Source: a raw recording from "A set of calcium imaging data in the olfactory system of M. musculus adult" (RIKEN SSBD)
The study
In vivo two-photon imaging at several levels of the mouse olfactory system (sensory neuron cell bodies, their axon terminals in glomeruli, mitral/tufted cells), comparing activity during nasal airflow and during odors at several dilutions.

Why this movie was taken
It is one recording of many in an odor series, made as a narrow fast-scanned strip to follow single sniff cycles. A living, tracheotomized mouse expresses GCaMP3 (brighter when calcium rises) in olfactory bulb mitral/tufted cells; that these are dendrites in glomeruli is inferred. Artificial sniffing, about 0.6 s per cycle (inferred). Odor: benzaldehyde 1:100 (inferred from the label), for 12 s; onset is not recorded, estimated at about 55 s from sampled trials of the series. Both panels show the same 175 x 24 µm strip. Top: fluorescence, gray. Bottom: blurred dF/F against the 48-53 s mean: black no change, red +30%, yellow +80%, white +150% or more, blue -25%, cyan -50%. Frames are 0.113 s apart, each averaging 4 scans, covering 48.0-75.8 s of an 81 s recording. No motion or bleaching correction.

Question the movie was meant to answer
Does mitral/tufted calcium signal change during sniffing and odor exposure, and if so when, where in the strip and in which direction?

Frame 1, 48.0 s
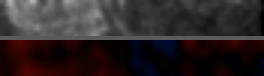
Mitral and tufted cells are the output neurons of the olfactory bulb. Each typically sends one apical dendrite into a single glomerulus, where its tuft receives glutamate from sensory axons that share one odorant receptor. Periglomerular and other local interneurons inhibit these tufts, so odor can raise or lower their activity. GCaMP3 reports the resulting calcium, from spikes and synaptic input, with a lag of tenths of a second. Because many sensory neurons also respond to airflow pressure, sniffing alone can drive this circuit in rhythm. The experiment asks what benzaldehyde adds to that rhythm.

Here the strip probably crosses one densely labelled glomerular tuft, a bright, mottled compartment about 65 µm wide, near the usual size of a mouse glomerulus. A darker border crossed by a thin oblique process, perhaps a dendrite, separates it from dimmer neuropil. That dimness may reflect fewer labelled dendrites or less GCaMP3, not less activity.

The system is at its pre-odor baseline, with artificial sniffing presumably under way. The bright tuft sits slightly above its mean, well under +30% in most places, while part of the dim neuropil is slightly below. This could be one phase of a sniff-locked calcium cycle, but a single frame cannot separate that from noise, especially in the dim region.

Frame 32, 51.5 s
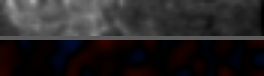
The tuft is already cycling with what is probably each artificial sniff. Its calcium rises and falls by about 5% around the mean every 0.6 s, with crests near 48.6, 49.1, 49.8, 50.4 and 51.0 s and troughs between them. That period matches the presumed sniff cycle, so airflow is probably driving sensory axons, and through them the mitral/tufted dendrites, before any odor. Other work finds such sniff-locked activity in odor-free air in both sensory neurons and bulb output cells [PMC7378796].

The dim neuropil cycles too, at the same period but with a smaller swing of about 3-4%. It is often high when the tuft is low, as at 49.6 s, and low when the tuft is high, as at 50.4 s. Its low resting signal therefore does not mean that its dendrites are silent.

Neither region drifts over these 3.5 s, so there is no sign of bleaching, and the tuft's structure is unchanged. A rhythmic focus shift could mimic such small swings, but one shift would have to brighten one region while dimming the other. At 51.5 s the tuft is passing through its mean on the way to another crest, so its near-zero change is a phase of the cycle rather than a loss of drive.

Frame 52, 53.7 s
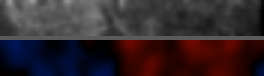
The tuft and the neighbouring neuropil keep cycling nearly out of phase before the estimated odor onset, as expected if nasal airflow drives both at different times in the sniff. The tuft troughs near 51.9 and 52.5 s, crests at 52.8 s, dips weakly near 53.1 s, crests again at 53.4 s and is low at 53.7 s. The neuropil is high near 52.0 s, weakly so near 52.6 and 53.2 s, and high again at 53.7 s. Most changes stay under about 10%. Over the whole baseline both regions follow a 0.60 s period, with the neuropil peaking about 0.2 s before the tuft.

The neuropil may hold dendrites of another glomerulus with different sniff timing. In other work, mitral and tufted cells lock to different parts of the sniff even without odor [PMC7378796], but which cells these are is unknown. Rhythmic focus shift is unlikely, because the same lead of about 0.2 s appears in three other recordings of this field and the outlines do not move.

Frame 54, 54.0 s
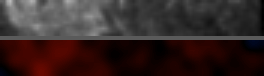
The tuft is entering the high-calcium phase of what is probably another sniff cycle. Its dendrites go from about 4% below their mean at 53.7 s, to slightly above it at 53.9 s, to about +8% at 54.0 s. Such a rise within about a quarter of a second fits a burst of airflow-driven sensory input seen through GCaMP3's lag, so the input itself probably began earlier.

The neuropil stays raised, near +7-8%, while the tuft recovers, and only then falls toward its mean. It therefore peaks about 0.2 s before the tuft, with a brief overlap. Different airflow timing at another glomerulus, or locally shaped inhibition, could produce that lead. One focus shift moving both regions in lockstep does not fit this order.

The swing is no larger than earlier ones and precedes the estimated onset, so I see no odor response yet.

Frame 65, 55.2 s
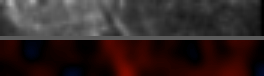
The tuft and the neuropil complete two more sniff-like cycles, and the neuropil again leads. It is raised at 54.3-54.4 s and falls to about 3% below its mean as the tuft crests near +8% at 54.6 s. It is high again by 54.9-55.0 s, and a weaker tuft crest follows at 55.1 s. Successive tuft crests at 54.0, 54.6 and 55.1 s fit the presumed sniff, and the repeated lead strengthens the case for different input timing or inhibition in the two regions.

At 55.2 s the oblique process between them brightens along its length, well outside its own baseline variation, to about +10% after blurring. If it is a mitral or tufted dendrite, calcium is probably rising there as spikes or synaptic input arrive. A slight focus shift could sharpen it too, but a process at the same place also brightens at about this time in three other recordings of the field, which favours calcium entry. The timing is close to the estimated odor onset, yet one sample is not an odor response, and the tuft remains within its baseline swing.

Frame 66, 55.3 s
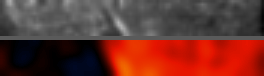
The neuropil beside the tuft abruptly raises its calcium, probably the first odor response. In one 0.11 s step it goes from near its mean to roughly +25-40% across its whole width, highest in the half next to the tuft and about +50% along parts of the oblique process. This is several times the earlier sniff-linked swings and falls at the estimated onset, though whether it outlasts this sniff is still open.

So fast and broad a rise suggests that sensory axons fired nearly together, driving many mitral/tufted dendrites at once. The tuft stays near its mean, with a sharp boundary along the process. Two glomeruli with different receptors, only one well driven by benzaldehyde, would explain this; the tuft may instead respond later or be inhibited.

The process brightened one sample earlier and now rises with the neuropil, so it probably belongs to the responding side and began taking up calcium slightly first. The dim resting signal there clearly did not mean unresponsive cells.

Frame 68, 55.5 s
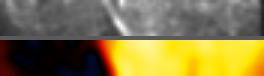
The dendrites in the neuropil keep loading calcium, reaching close to twice their baseline fluorescence in roughly a third of a second, so this is a strong excitatory response, probably to benzaldehyde. The part nearest the tuft leads, reaching about +80% at 55.4 s while the rest is nearer +65-70%. By 55.5 s the near part is at about +105% and the rest near +90%, and their mottled dendrites outshine the tuft. The last step is about half the one before in every part, so the rise to this first sniff is slowing throughout. GCaMP3's lag means spiking may have slowed already.

A rise this shared, over about 100 µm, fits one large glomerulus whose output dendrites receive common sensory input. The lead could reflect earlier or stronger input there. The process brightens further along that edge, supporting its place on the responding side.

The tuft stays near its mean with mixed signs, showing neither spillover excitation nor clear inhibition. A focus shift would hardly double one side and spare the other. Whether the response outlasts this sniff remains open.

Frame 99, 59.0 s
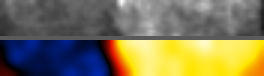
The responding dendrites hold their calcium high for more than three seconds and pulse with what is probably every sniff, as expected if each inhalation brings more benzaldehyde to the same sensory axons. After a first step to about +93% at 55.5 s, they crest near +127% at 56.1 s, +125% at 56.7 s and +122% at 57.3 s, with patches around +150%. Later crests are near +105%. Troughs of roughly +75-93% separate them at the baseline sniff's 0.6 s period. The slow sag from crest to crest could come from receptor adaptation, transmitter depression or inhibition.

The tuft changes the other way. It slips below its mean from 55.7 s, reaches about -10% by 58.2-59.0 s, and almost loses its own sniff rhythm. This suggests suppression, probably through interneurons recruited by the active neighbour, or less airflow-driven input. The faint ripple that remains follows the neighbour's timing, so it may be stray light from there.

The oblique process peaks with its neighbours near +110%, then falls from about 57 s and is nearly invisible by 58.5 s, although the dendrites beside it keep pulsing. The same brief response recurs in three other recordings of this field, so it is probably a dendrite of a cell that fires only at odor onset. A chance focus shift would not repeat on that schedule.

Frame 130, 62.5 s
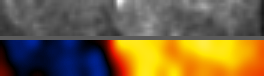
The responding dendrites are slowly losing calcium while the odor is probably still present, since its estimated end is near 67 s. They still pulse with what is probably each sniff, but the crests ease from about +106% at 59.1 s to +100% at 60.9 s and +94% at 62.1 s, and the troughs from about +80% to +65%. At 62.5 s they are leaving a trough, so that low value is mostly sniff phase. All parts of the region fall by a similar fraction, so the whole glomerulus seems to share one decline. Receptor adaptation, synaptic depression or growing inhibition all remain possible.

The tuft stays below its mean but is slowly recovering. It rises from about -10% near 59.5 s to about -7% by 60.5 s and -4 to -7% by 62 s, with its own sniff rhythm still nearly absent. Such persistence fits sustained suppression or reduced airflow drive that is beginning to lift. The partial recovery argues against bleaching as the main cause.

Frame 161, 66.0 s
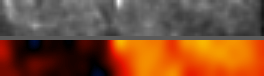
The tuft is coming out of its suppression while its neighbour is still active and the odor is probably still on. Its dendrites stay about 6% below their mean to 63.1 s, approach it by 64.5 s and reach about +4-6% by 65.5-66.0 s, with the outer part near +10%. This argues against bleaching as the cause of the dip. Inhibition may be waning, or airflow-driven input returning. Recovery during the odor is not a fixed outcome: in other recordings of this field the tuft either recovers earlier or stays suppressed until the odor response ends.

The responding dendrites keep pulsing with what is probably each sniff as they sag a little further. Crests near +86-90% at 62.7-63.3 s become about +83% by 65.7 s, and troughs fall from about +60-65% to +52-55%. The sample at 66.0 s is one of those troughs. This is consistent with adapted but continuing odor drive. Because the tuft recovers while its neighbour declines only slightly, simple release from the neighbour's inhibition would explain the recovery poorly.

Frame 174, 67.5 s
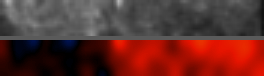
The responding dendrites pulse with what is probably each sniff, then lose much of their odor-driven calcium. They climb from about +52% at 66.0 s to +79% at 66.3 s, fall to about +49% at 66.7 s and return to +78% at 66.9 s. Each inhalation probably delivers benzaldehyde, while GCaMP3's slow decay keeps calcium raised between bursts.

By 67.5 s they have sunk to about +24%, well below the preceding troughs and across the whole region. This fits odor drive ending near the estimated 67 s. At a 0.6 s period the next crest is due about now, but a late sniff must still be excluded.

The tuft slips back to its mean near 66.7 s, then makes a small rise to about +8% at 67.2 s, some 0.3 s after its neighbour's last crest. That is close to its own pre-odor place in the sniff, so its airflow rhythm may be returning just as odor drive fades.

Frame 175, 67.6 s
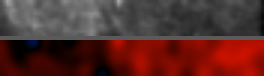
The responding dendrites keep clearing calcium just when another sniff-linked rise should be under way, which strengthens the case that benzaldehyde drive has ended. Most of the region falls from about +20-35% to +10-20%. With peaks 0.6-0.7 s apart, the pulse after 67.0 s was due about now, yet no part of the region turns upward. A late sniff is still possible, so one more sample is needed.

The fall from near +80% at 67.0 s is about fourfold or more in 0.6 s, roughly what GCaMP3 decay would give if little new calcium were entering. Active inhibition need not be invoked. The far part stays highest, near +20-25%, perhaps because its dendrites clear calcium more slowly or stopped later, though that difference is small.

The tuft stays near its mean, and its slight positive shift is within baseline flicker. Its steadiness argues against a focus shift as the cause of its neighbour's fall, and it shows no rebound excitation as the odor response ebbs.

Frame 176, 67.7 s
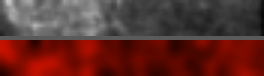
The tuft raises its calcium while its neighbour keeps clearing, so airflow is probably still driving the circuit although benzaldehyde input has stopped. Most of the tuft goes from about +5% to +13-24% in one 0.11 s step, roughly half a second after its weak rise at 67.2 s, so another sniff-linked rise was due.

The responding dendrites, usually the earlier to rise, instead slip to about +8-17% and are now 0.8 s past their last crest. A late or missing sniff therefore explains their lost pulse less well than odor removal does.

The tuft's rise is already larger than any baseline swing. It could include rebound from inhibition, which I had seen no sign of at 67.6 s. Its rim and texture look sharper, but a similar rise comes at nearly the same moment in three other recordings of this field, so a chance focus shift is an unlikely cause. The next samples must show whether it falls with the sniff.

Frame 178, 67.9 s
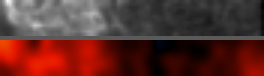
The tuft's calcium surges beyond its baseline sniff swings just as its neighbour's odor response finishes clearing. Most of its dendrites climb from about +10-25% at 67.7 s to +25-40% at 67.8 s, then ease slightly by 67.9 s. A rise of about 0.2 s fits a synchronous burst of sensory input, probably the airflow-driven sniff already under way. The extra size suggests that the tuft now answers airflow more strongly, perhaps through rebound or release from odor-time inhibition, or because its sensory neurons recover from suppression by benzaldehyde. My finding of no rebound at 67.6 s may have been too early.

The neighbouring dendrites return nearly to their mean, with small patches slightly below it and only the far edge still near +15-20%. Their missing sniff pulse supports odor removal. A small focus shift could exaggerate the rim's +40-50%, but the gain spans the tuft's interior while its texture changes little. Whether it recurs with the next sniff remains open.

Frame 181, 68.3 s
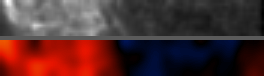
The tuft begins a second strong calcium rise, so the surge at 67.8 s was not a single rebound: its dendrites are probably answering successive sniffs from a higher level than before odor. They ease to about +18% at 68.0-68.1 s, then climb in one step to roughly +26% by 68.3 s, while the last crest is only half a second back and the next is due. The trough also stays well above the pre-odor mean, perhaps because GCaMP3 had not fully decayed or because the cells keep a higher tonic drive. Release from odor-time inhibition or recovery of sensory input could cause either. The rise spans the interior with outlines steady, which makes focus shift a weak explanation.

The neighbouring dendrites finish clearing and slip about 2-3% below their mean across most of the region as the tuft rises; only the far edge stays slightly positive. This could be inhibition or lost tonic input after odor, but baseline sniff cycling reached similar depths, so ordinary sniff phase may suffice.

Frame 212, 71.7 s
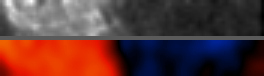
The tuft keeps building its post-odor calcium elevation for more than another second and then holds it, so this is a slow gain rather than a brief rebound. Crests climb from about +39% at 68.4 s to +51% by 69.6 s and stay near +50% to 71.4 s, with a local patch near +75% at 70.2 s. Troughs rise as well, from +18% to about +34%. The tuft therefore carries a higher tonic level with what is probably a sniff rhythm of about 9% on top, larger than before odor but timed at the same point in the 0.6 s cycle. At 71.7 s it is just leaving a trough. Stronger airflow-driven input or waning inhibition could produce this, partly summed over sniffs by GCaMP3's decay.

The neighbouring dendrites sit about 4-6% below their mean throughout, and their baseline sniff rhythm is absent. This steady loss cannot be a sampled phase. They may have lost airflow drive because their sensory neurons are adapted, or be inhibited by the active tuft.

By 71.7 s a bright spot in the tuft fades while another sharpens. Similar local patterns develop after odor in the other recordings, so these changes are not simply chance focus drift.

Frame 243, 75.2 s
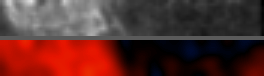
The tuft holds most of its post-odor gain, with a slow decline, while the neighbouring dendrites return to their pre-odor level. Tuft crests ease from about +52% at 72.0 s to +50% at 73.2 s and +45% at 74.9 s, and troughs from about +33% to +28-30%. The sniff-like rhythm continues throughout, and 75.2 s catches a trough near +28%, so most of the apparent fall in that sample is sniff phase.

The neighbour stays about 2-6% below its mean until 74.1 s, then reaches near zero with mixed signs by 74.6-75.2 s, still without a clear sniff rhythm. Sensory neurons recovering from adaptation could restore its tonic drive, and its renewed activity could restrain the tuft through interneurons. Both changes are too gradual to say which comes first, so neither can be called the cause of the other. Still raised about eight seconds after the estimated odor end, the tuft shows a lasting gain rather than a brief rebound.

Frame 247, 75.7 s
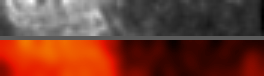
The tuft still answers what is probably each sniff with a calcium transient riding on its raised level. Its dendrites climb from a trough near +28% to about +48% by 75.6 s, close to earlier post-odor crests, then ease to about +43% by 75.7 s. A shared rise over about 0.3 s fits a synchronous burst of airflow-driven input, larger than the baseline swings.

The neighbouring dendrites rise too, from near their mean to about +7% across the whole region, their highest level since the odor response cleared, and the oblique process and a bright patch beside it brighten with them. Airflow drive there may be returning as adaptation or inhibition wears off. The rise does not keep the region's old sniff timing, which would have put its crest near 75.3 s, so it may be a tonic recovery rather than one sniff response. Because both regions rise together, simple mutual suppression does not explain this cycle. The tuft's outlines stay largely steady.

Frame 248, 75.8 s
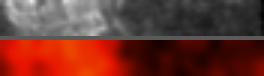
The tuft is clearing calcium after its latest burst, the falling phase of what is probably one sniff. Its dendrites drop together from about +43% to +34% in one step, as they did after earlier crests. A fall this quick suggests that little new calcium is entering.

The neighbouring dendrites stop rising and hold near +7%. That level is small, but it covers the whole region and has lasted several samples, so it is more than flicker and may be the start of recovered airflow drive; no sniff rhythm has yet reappeared there.

The recording shows two opposite histories. In one region, probable benzaldehyde excitation pulses with the sniff, adapts and clears, leaving that region for several seconds slightly below its mean and without its airflow rhythm. In the tuft, mild suppression with a nearly lost sniff rhythm gives way to a raised level and a stronger rhythm. About nine seconds after the estimated odor end, that gain persists; whether inhibition or altered sensory input causes it remains unresolved.

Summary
Mitral/tufted dendrites collect glomerular input from sensory axons, while local interneurons restrain them. The strip probably crosses a bright tuft and part of a dimmer, neighbouring glomerulus. From 48 to 55 s both cycle weakly, by about 5% and 3-4%, with a 0.60 s period matching the presumed sniff; the neighbour peaks about 0.2 s before the tuft.

At 55.3 s the neighbour's calcium jumps across its whole width. It reaches about +90-105% by 55.5 s and crests near +125% at 56.1-56.7 s, with patches around +150%. It then pulses at the sniff period throughout the response while sagging to about +50-80%, so sensory drive probably adapts but continues. It clears from 67.0 to 67.9 s with its next pulse missing, as expected when odor ends, then sits about 5% below its mean, without its airflow rhythm, until about 74 s.

The tuft instead dips to about -10% by 58-60 s, nearly loses its sniff rhythm, and is back at its mean by 65 s. From 67.7 s its level climbs, with sniff-period transients reaching about +50% from 69.6 s, and it remains raised at 75.8 s.

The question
Mostly answered. The signal clearly changes, and the direction depends on place. Before odor, both regions follow the presumed sniff at different phases. The neighbouring dendrites rise strongly from 55.3 s, pulse until 67 s and are slightly below their mean by 68.3 s. The tuft is mildly suppressed during the first part of the response and raised after it. The main changes recur in three other recordings of the field: the neighbour's response, the tuft's early dip and its later gain. The timing strongly suggests benzaldehyde, but onset was not recorded and there is no blank-air trial. Without an airflow trace the phase relative to inhalation is unknown. The repeatable timing makes chance focus shift an unlikely cause of the main changes. Percentages are lower limits, because the detector offset was not subtracted.

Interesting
1. After odor the tuft's level and sniff-period rhythm both grow, the rhythm from about 5% to 9%, while the neighbour's rhythm disappears. During odor the pattern is reversed. Release from inhibition, recovery of sensory input or adaptation could cause this. I am confident of the exchange, which recurs in the other trials, and unsure of the cause. Blank-air trials, axon-terminal imaging and local GABA receptor block would separate these.

2. The neighbour leads the tuft by about 0.2 s before odor in all four recordings, suggesting glomerulus-specific sniff timing or different proportions of mitral and tufted dendrites. Confidence in the lead is high, in its cause low. Recording airflow while varying the sniff rate, with separately labelled mitral and tufted cells, would test it.

3. The oblique process brightens one sample before the broad response, then falls from about 57 s and is nearly invisible by 58.5 s, while its neighbours stay active. This recurs in all four recordings, so it is probably the dendrite of a cell that fires only at odor onset. Confidence is moderate. A calcium-insensitive red label in the same cells, with a z-stack to trace the process, would identify it.

